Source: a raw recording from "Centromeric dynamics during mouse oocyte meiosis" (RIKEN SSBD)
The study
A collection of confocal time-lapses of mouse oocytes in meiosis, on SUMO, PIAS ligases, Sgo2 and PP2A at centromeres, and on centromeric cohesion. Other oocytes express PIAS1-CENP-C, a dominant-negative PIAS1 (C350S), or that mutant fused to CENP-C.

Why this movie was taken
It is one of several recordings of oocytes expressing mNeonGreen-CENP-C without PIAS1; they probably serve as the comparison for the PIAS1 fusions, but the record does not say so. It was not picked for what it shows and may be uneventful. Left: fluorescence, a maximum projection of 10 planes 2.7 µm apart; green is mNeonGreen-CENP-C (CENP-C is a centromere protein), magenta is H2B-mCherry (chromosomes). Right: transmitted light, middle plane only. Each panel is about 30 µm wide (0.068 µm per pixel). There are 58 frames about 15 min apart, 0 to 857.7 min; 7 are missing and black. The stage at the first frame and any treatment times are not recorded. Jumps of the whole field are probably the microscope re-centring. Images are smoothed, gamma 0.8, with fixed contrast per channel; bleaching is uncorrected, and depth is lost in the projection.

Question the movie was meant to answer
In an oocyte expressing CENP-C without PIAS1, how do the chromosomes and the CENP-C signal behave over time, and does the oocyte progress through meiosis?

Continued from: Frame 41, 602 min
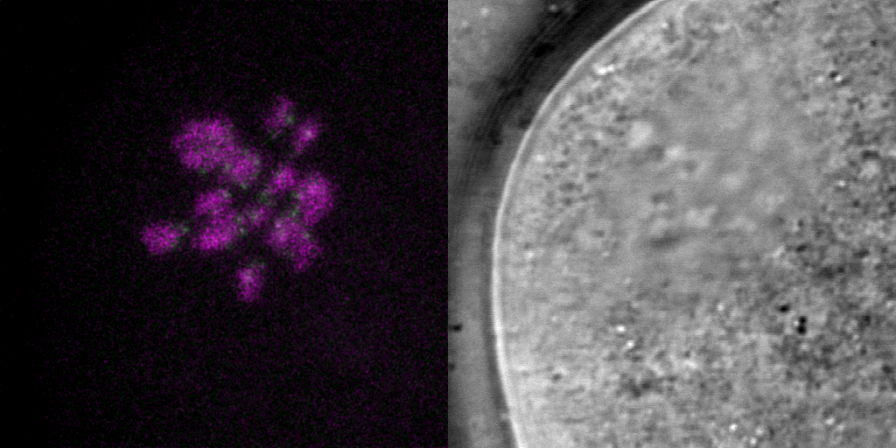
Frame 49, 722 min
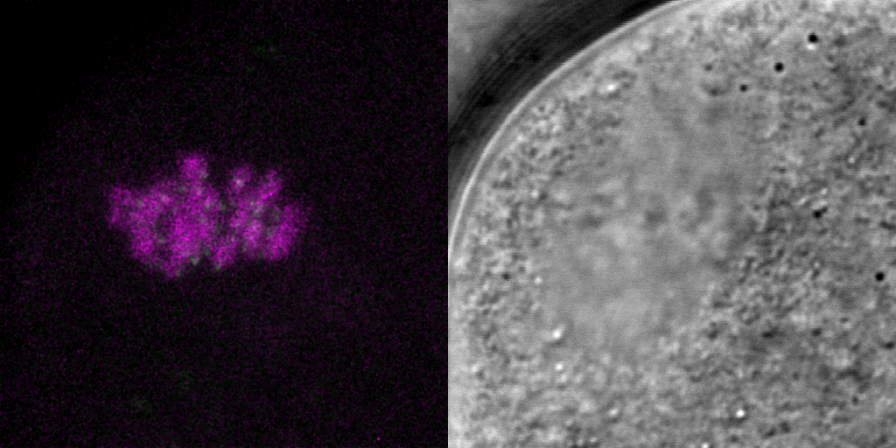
The oocyte is still holding a metaphase II plate, and its spindle has swung back from a nearly end-on to a side-on view. From 602 to 677 min the chromosomes form an open rosette, with roughly 16–18 separable bodies, close to the expected 20 dyads. Many carry CENP-C at their inward end while arms radiate outward, as expected for near-terminal centromeres held in the spindle. By 707 min they form a band, and by 722 min it measures about 13 by 8 µm.

The spindle region turns too: a rounded smooth zone becomes elongated across the plate, and by 722 min faint CENP-C patches reappear on both sides, about 24 µm apart, probably at the poles. This favours rotation over the loss of alignment I left open at 602 min, although the uneven plate may still be tilted. Actin-driven spindle movement or rolling of the oocyte could cause it.

More than three hours after the plate formed, no sister sets have separated, which strengthens the case for cytostatic arrest.

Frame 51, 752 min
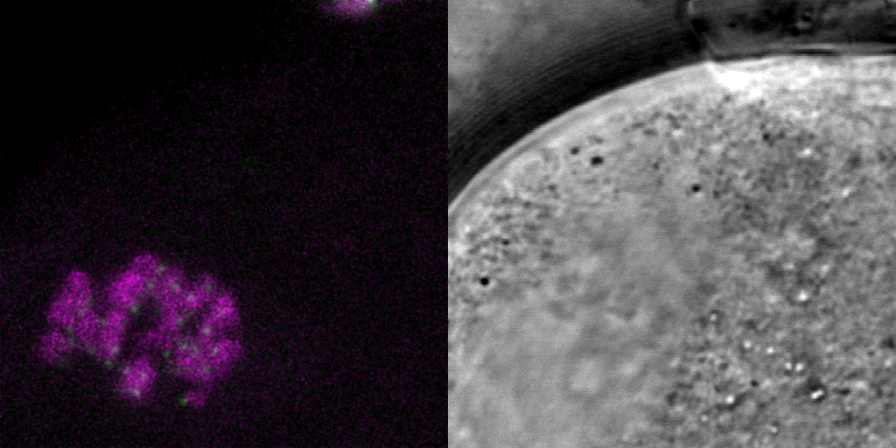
The oocyte still holds a metaphase II plate, but that plate is tilting again or loosening rather than settling side-on. The band of 722 min opens by 737 min into two uneven rows of bodies, then by 752 min into an irregular ring about 14 by 10 µm, with two bodies partly detached on its lower side.

The two rows could suggest anaphase II, but chromatin still bridges them. They do not move apart, and CENP-C does not consistently lead outward. Sister sets therefore have not separated. Faint presumed pole patches remain on both sides at 737 min, about 24 µm apart, and one is still about 13 µm from the plate at 752 min; the other would lie near or beyond the field edge. The spindle is therefore not end-on, and a moderate tilt could open the plate this far, although real misalignment of the detached bodies remains possible.

The first polar body is back in view across a clear boundary, with a compact H2B-mCherry mass carrying CENP-C about 26 µm from the oocyte's chromosomes. Its chromatin has persisted, while the second spindle lies well to one side of it. Rolling or re-centring could explain its return.

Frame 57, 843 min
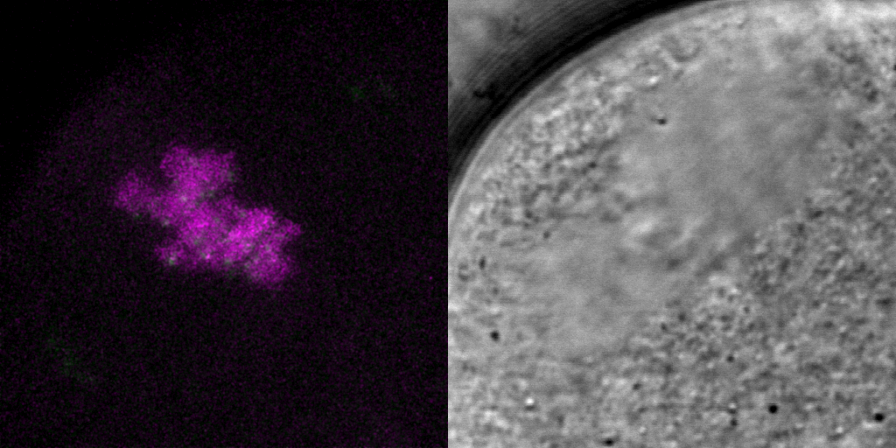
The oocyte is holding metaphase II, and its spindle has returned to a side-on view. The irregular ring of 752 min is a band about 13 by 5 µm by 782 min, so rotation explains that ring better than lasting misalignment. Smooth cytoplasm again flanks the plate, and from 782 min faint CENP-C patches lie on both sides in every frame, about 30 µm apart at first and 28 µm by 843 min, roughly across the plate and probably at the poles of a spindle lying along the cortex.

The plate is not rigid. At 813 min an arm of chromatin reaches toward one presumed pole with CENP-C at its tip, and at 828 min bodies project from both faces; by 843 min the band is more compact, though still ragged. Some dyads may be pulled off the plate and brought back as attachments adjust, but residual tilt could contribute.

No sister sets separate more than five hours after plate formation. That strongly suggests cytostatic arrest, with sister centromeres still held together by cohesin.

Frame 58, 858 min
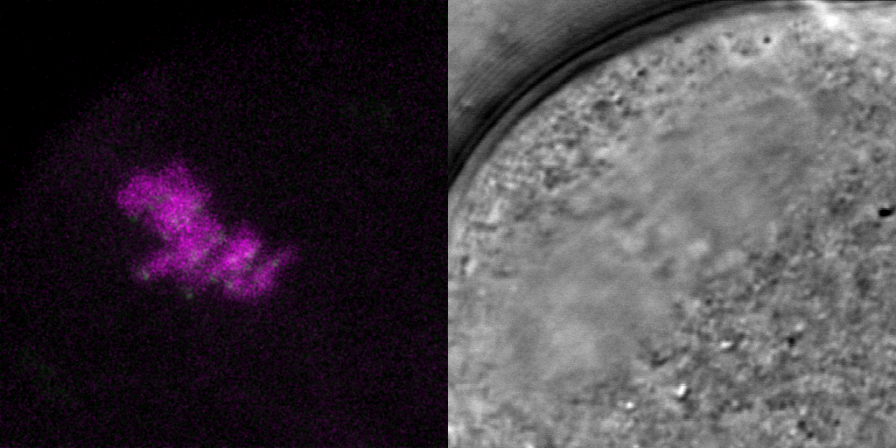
The oocyte ends the recording still in metaphase II, with its dyads under spindle pull but no sister separation. The chromosomes keep an oblique band about 14 by 5 µm between two smooth zones, so the spindle stays side-on along the cortex.

The plate remains ragged. A chromatin arm with CENP-C at its tip reaches further toward the lower presumed pole, and a CENP-C dot sits almost clear of chromatin on that side, probably a centromere pulled poleward by kinetochore fibres. At the plate's lower end, chromatin resolves into short rods lying along the spindle axis. No matching set moves toward the other pole, so this is local adjustment, not anaphase II.

Some 5.5 h after plate formation, cytostatic arrest remains the best reading. This oocyte expressing CENP-C without PIAS1 therefore completed one division and kept sister chromatids together. CENP-C dots are now faint, but bleaching and depth prevent reading that as centromeric loss.

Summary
The oocyte completed meiosis I and then held a metaphase II plate. At 0 min its germinal vesicle was intact. By 15 min the envelope had broken down, probably through CDK1 activation, and chromatin was condensing into bivalents, homologues held together by crossovers and arm cohesin. These spread around a chromatin-free space (60–105 min), then stretched in parallel with CENP-C at opposite ends (181–211 min) and formed a plate (316–361 min). Kinetochore microtubules probably drove this, but no spindle was labelled.

Homologues separated between 361 and 376 min with centromeres leading, implying separase cleavage of arm cohesin. A cortical cleft appeared by 406 min, and a boundary lay between oocyte and polar body chromosomes by 436 min. Without rebuilding a visible nucleus, the oocyte scattered its chromosomes (466–497 min), then formed a second plate by 527 min. The plate turned and loosened, but sister sets did not separate by 858 min, consistent with cytostatic arrest. In other mouse oocytes, separase inhibition rather than robust protection keeps pericentromeric cohesin intact at this stage [PMC12436617].

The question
The movie answers most of the question, but only partly overall. This oocyte does progress: envelope breakdown (0–15 min), a metaphase I plate (361 min), homologue separation (376 min), polar body formation (406–482 min) and a metaphase II plate (527–858 min) are clear.

CENP-C moves from clusters to smaller dots that face the central space, mark both ends of bivalents, and lead at anaphase; it also coats arms twice. Its late dimming cannot be read as centromeric loss because of bleaching and depth. Overlap prevents counting 20 chromosomes or resolving sister centromeres, so accurate segregation and intact cohesion are unproven. One oocyte, without a PIAS1 fusion beside it, cannot show an effect of PIAS1. Timing also varies without PIAS1: of two sibling oocytes expressing CENP-C, one divided about 7.5 h after envelope breakdown, against 6 h here, and one was still in metaphase I after 13 h.

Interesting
1. CENP-C coats arms after envelope breakdown, falls about fivefold relative to H2B by 361 min, more than doubles again at 391–436 min, and drops to a third in the oocyte by 451 min while the polar body's set keeps nearly twice as much. A sibling oocyte that divided shows the same fall, return and fall. Bleaching cannot explain the return or the difference between sets. Chromatin affinity may follow CDK1 activity, but expressed CENP-C may also be in excess. The recurrence is convincing, its cause uncertain. Test with endogenously tagged CENP-C, dose series, CDK1 inhibition and FRAP.

2. Faint CENP-C patches lie on either side of the chromosomes, mostly 24–30 µm apart, from about 226 to 361 min and again from 722 to 858 min. They turn with the plates, and two sibling oocytes have similar ones near the spindle ends. They may mark spindle poles, or be autofluorescence. That they sit at the poles is moderately secure; that they contain CENP-C is not. Test with pericentrin and tubulin labels, uninjected controls and another CENP-C tag.

3. Late metaphase II chromatin reaches poleward with CENP-C at its tip (813 and 858 min). This could be attachment correction, a misaligned dyad, or an early single chromatid from weakened cohesion. The protrusion is clear, its identity is not. Test with chromosome spreads, Rec8 and Sgo2 staining, and faster three-dimensional imaging with labelled microtubules.

